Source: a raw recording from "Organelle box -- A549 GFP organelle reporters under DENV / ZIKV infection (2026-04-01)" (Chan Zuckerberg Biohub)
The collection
Live human A549 lung adenocarcinoma cells, each well carrying one GFP-tagged organelle marker (SEC61B, TOMM20, EEA1 or CLTA), were imaged in 3D on a spinning-disk confocal in uninfected, dengue-infected and Zika-infected wells. For TOMM20 the archive lists 17 dengue, 16 Zika and 6 uninfected fields. Fields of one well may overlap and are not independent replicates.

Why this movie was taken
It is one field from dengue well B3, not selected for what it shows. Left panel: GFP-TOMM20, marking the mitochondrial outer membrane, as a maximum projection that may not span the whole cell depth (gamma 0.7, fixed contrast; brightest parts can saturate). Right panel: label-free phase of the same field, one plane. Scale 0.352 µm per pixel. There are only 4 frames, at 0, 6, 12 and 18 h after the first frame; virus was added a few hours before filming, exact time and dose not given. No channel shows which cells are infected. Cells can move, divide or detach unseen between frames. No correction for bleaching, drift or focus was added.

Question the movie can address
Do the mitochondrial network, its brightness and distribution, or the cells' number and shape change over 18 h in a dengue-exposed well, or do they stay the same?

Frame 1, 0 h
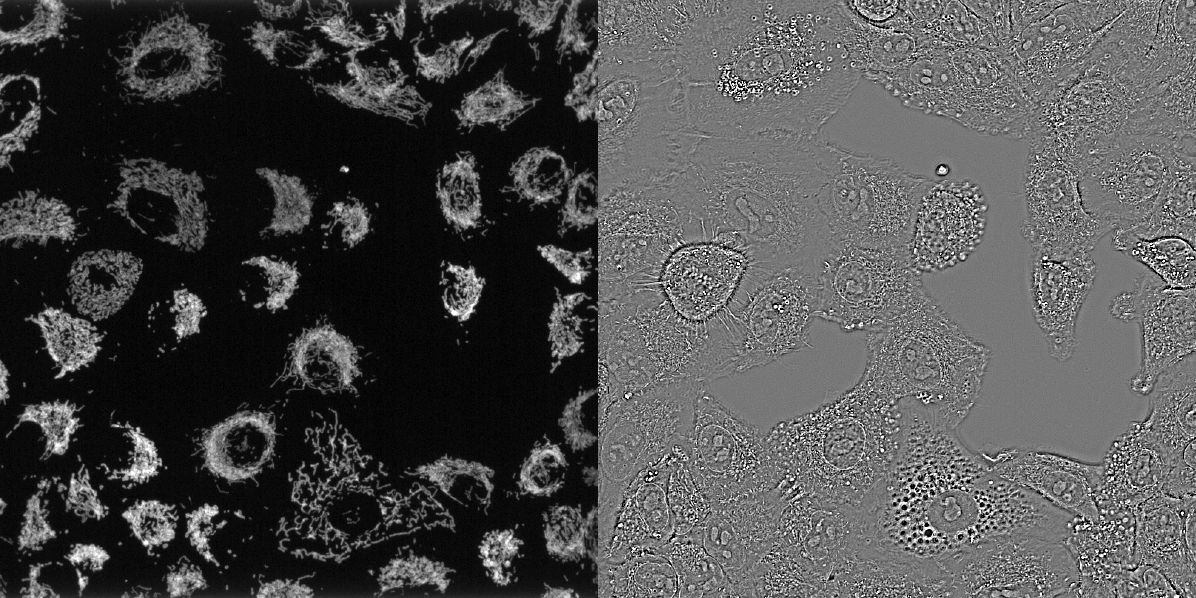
These A549 lung epithelial cells keep mitochondria as a dynamic network: fusion (mitofusins, OPA1) lengthens the tubules, DRP1 divides them, and microtubule motors set their position. GFP-TOMM20, part of the import receptor in the outer membrane, outlines that network without reporting respiration or membrane potential. Dengue replicates on ER membranes, which contact mitochondria. Other studies report both elongation, linked to NS4B and reduced DRP1 activity, and fragmentation, linked to mitofusin cleavage by the viral protease, so either direction is plausible here.

Virus has already been present for hours, so this is not an uninfected baseline. The cells form a spread, incomplete sheet with open gaps, and most gather mitochondria beside or around the nucleus as crescents or rings, leaving the periphery sparse. Form already varies: some cells have fine radiating tubules, others compact, clumpy masses. One large cell, packed with vacuoles or droplets, threads long, sparse tubules between them. A rounded cell held by retraction fibres contains short, separate mitochondria, which fits mitotic entry, when DRP1-driven fission is normal, though no condensed chromosomes are clear. A granular, compact cell at the gap edge may be stressed. None of this identifies infection; the mixture is the reference for later change.

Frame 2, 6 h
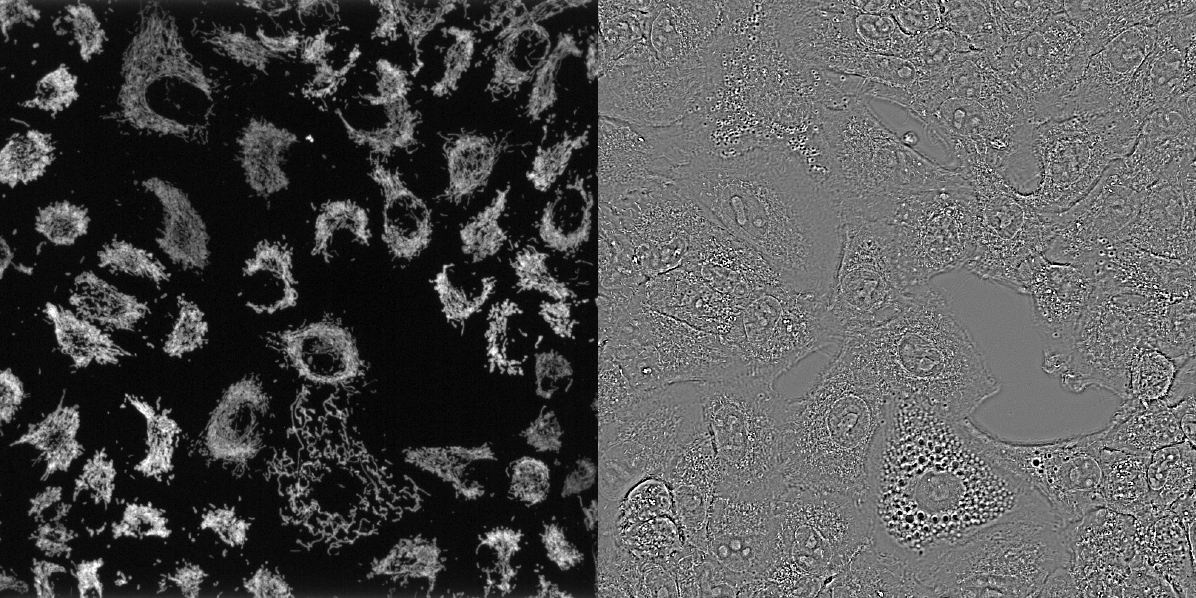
The cells are behaving like a growing, motile epithelial sheet. They have moved and spread into the open space, so bare substrate falls from about a tenth of the field or more to about 3%, one smaller hole and a few slits. Division also contributes: a tight, high-contrast pair sharing one rounded outline now stands where one of two adjoining cells was, each half with its own small network, as expected just after cytokinesis. The earlier rounded cell is gone, and two flat neighbours with separate networks lie in its place, which supports mitosis there too, although the division itself fell between frames.

The granular cell I called possibly stressed has flattened, with a broader mitochondrial crescent, so it was more likely still spreading than dying.

Mitochondria remain mostly tubular and perinuclear, with similar TOMM20 brightness overall. Their crescents and rings have reshaped as cells moved, probably through microtubule transport. Some cells hold shorter, thicker pieces and a few are dim. The vacuole-filled cell is more tightly packed, with vesicles up to about 2.5 µm across, and its tubules wind between them. No shared shift toward fragmentation or elongation is visible, which does not rule out infection.

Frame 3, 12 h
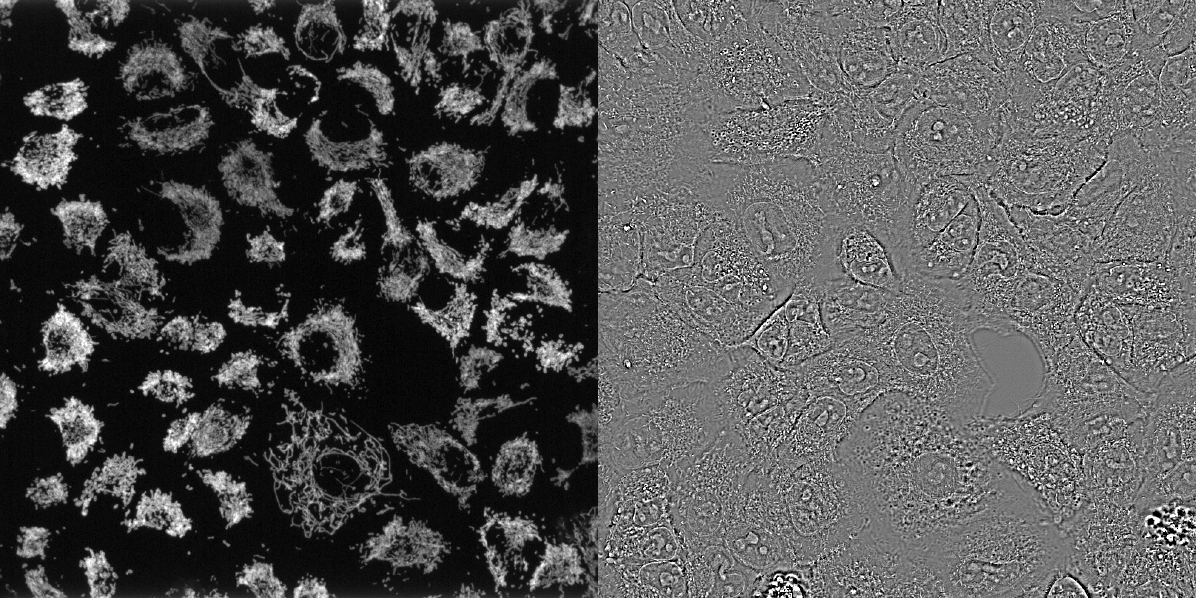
The sheet keeps closing and crowding: cells have spread into the remaining hole, now under 1% of the field, and sealed the slits. Division is adding cells. A large droplet-laden cell with one broad network has been replaced by two neighbours, each carrying droplets and a network of less than half the former size, so it very probably divided and shared both out. Two small matched cells also lie where the once-granular cell had spread, probably its daughters.

The vacuole-filled cell has changed most. Its large vesicles have largely given way to smaller ones, while its tubules, no longer winding between them, run as long smooth threads and encircle the nucleus. If the vesicles were lipid droplets, lipolysis or lipophagy could have consumed them, and dengue is known to induce lipophagy (PMC3185800). If they were endosomal vacuoles, they may have shrunk or fused with the surface. The images cannot separate these.

A minority of cells now hold shorter, rounder mitochondria, most clearly some small bright cells beyond the hole, but typical mitochondrial elongation across the field is almost unchanged from 6 h. Fission is plausible in those cells; crowding, recent division or stress could produce it as well as infection. Two vesicle-rich, high-contrast bodies at the field edges show little or no TOMM20 at this depth, so they may be dying cells lifting off.

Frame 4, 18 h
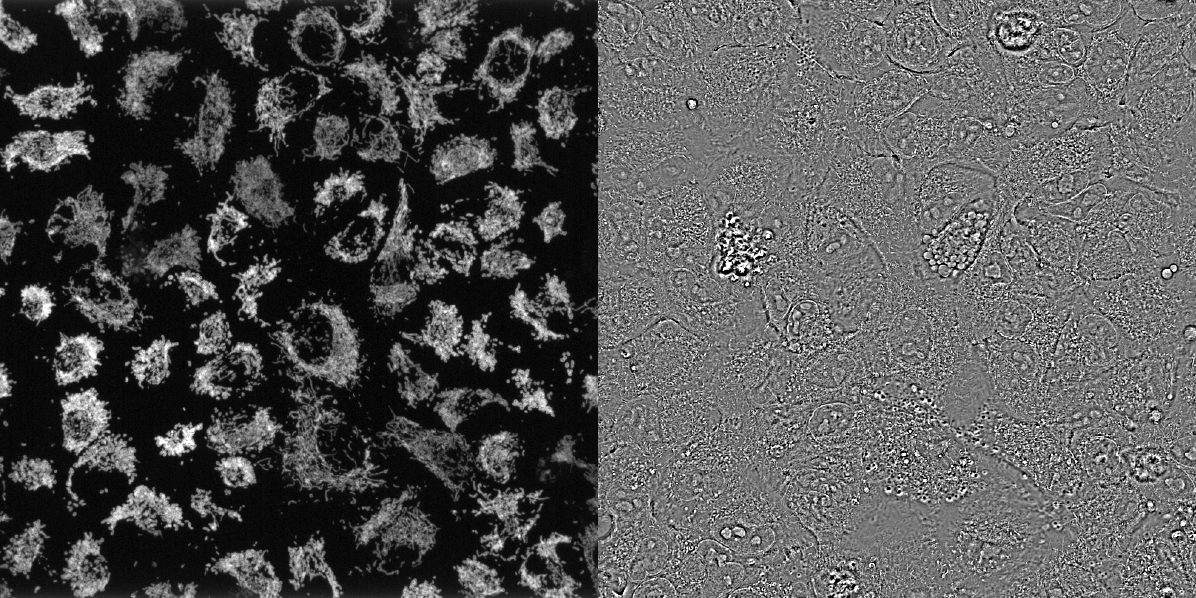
The sheet has closed. Where the last hole lay, a thin, smooth lamella with fine texture now covers the substrate, so survival and spreading still outweigh loss. More small mitochondrial masses share the field, consistent with continued division or inward migration.

More cells look stressed or dying than before. A large blebbed body among intact neighbours shows only faint, blurred TOMM20, probably a dying cell lifted out of the imaged depth. The large dim cell that lay there at 12 h can no longer be followed as one network; two dim masses flank the body, so that cell may have divided or been damaged. Other high-contrast bodies, also nearly empty of TOMM20, stand elsewhere in the sheet. In the matched pair that replaced the granular cell, one partner is now filled with bright vesicles, its short mitochondria ringing them, while the other stays flat against it. Vacuolation, early death or an engulfed neighbour could explain this. Dengue can kill cells, but so can ordinary culture turnover.

The large vesicle-rich cell keeps tubules, now finer and packed into a denser crescent beside the nucleus. Elsewhere, short, clumped networks still sit beside filamentous ones at similar brightness, and the minority with rounded mitochondria has not grown. No mitochondrial change here can be assigned to dengue without an infection marker.

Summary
A549 cells spread, migrate and divide to fill open substrate, while fusion, fission and microtubule motors reshape their mitochondria. GFP-TOMM20 reports the outer-membrane network, not its respiration. At 0 h the sheet has wide gaps and perinuclear mitochondria, ranging from filamentous to clumpy. By 6 h bare substrate has dropped to about 3% of the field; a fresh pair shares one rounded outline, and two flat neighbours lie where a rounded cell stood, so mitoses fell between frames. By 12 h under 1% is bare, a droplet-laden cell has been replaced by two, and a minority of cells hold short, rounded mitochondria beside others that stay filamentous. A vacuole-filled cell, more tightly packed at 6 h, loses most of its big vesicles by 12 h while keeping long tubules. By 18 h the last hole is covered by a thin lamella. Several blebbed bodies, nearly empty of TOMM20, look like dying cells, but net gain, by division or inward migration, has outweighed loss.

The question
The movie answers this partly. Cell number and packing clearly change: the gaps close, and TOMM20-filled area rises from about 27% to 38% of the field. Brightness within the networks stays within about 10%, with under 0.1% of the signal saturated, so neither strong loss nor strong gain of TOMM20 is seen; bleaching and incomplete depth still limit that. Mitochondria stay mainly perinuclear, and their typical length and elongation hardly change. Cells with mostly rounded mitochondria go from roughly a tenth to a fifth, a small rise resting on few cells. One sparser uninfected field, from another well, closes its gaps and shows a similar or larger rise, so this trend is not specific to dengue exposure. Uninfected fields also show some rounded or shrunken cells, so the dying bodies cannot be assigned to virus. Without an infection marker, a real effect confined to some cells would be missed.

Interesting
1. The vacuole-filled cell fills further by 6 h, clears its large vesicles by 12 h, and its tubules go from winding between vesicles to long smooth threads, then to a finer, denser mesh by 18 h. Clearing could free space for the network. I am fairly sure of the clearance, although phase is a single plane, but not of vesicle identity. Neutral-lipid and endolysosomal dyes, with faster imaging, would test this.

2. The blebbed, granular cell at the gap edge flattens by 6 h, is replaced by two closely joined cells at 12 h, and by 18 h one of them is vesicle-filled while the other stays flat. This could be vacuolation, cell death or cell-in-cell engulfment after a division. My confidence in the lineage is moderate, in the cause low, because six hours are missing each time. Membrane labelling, z-stacks and a death marker would separate these.

3. The droplet-laden cell appears to divide between 6 and 12 h, and both successors carry droplets and similar-sized networks. Roughly even sharing of both would fit partition by dispersal through the cytoplasm. My confidence in the division is fairly high, in the mechanism low. Imaging every few minutes with a droplet dye would test it.

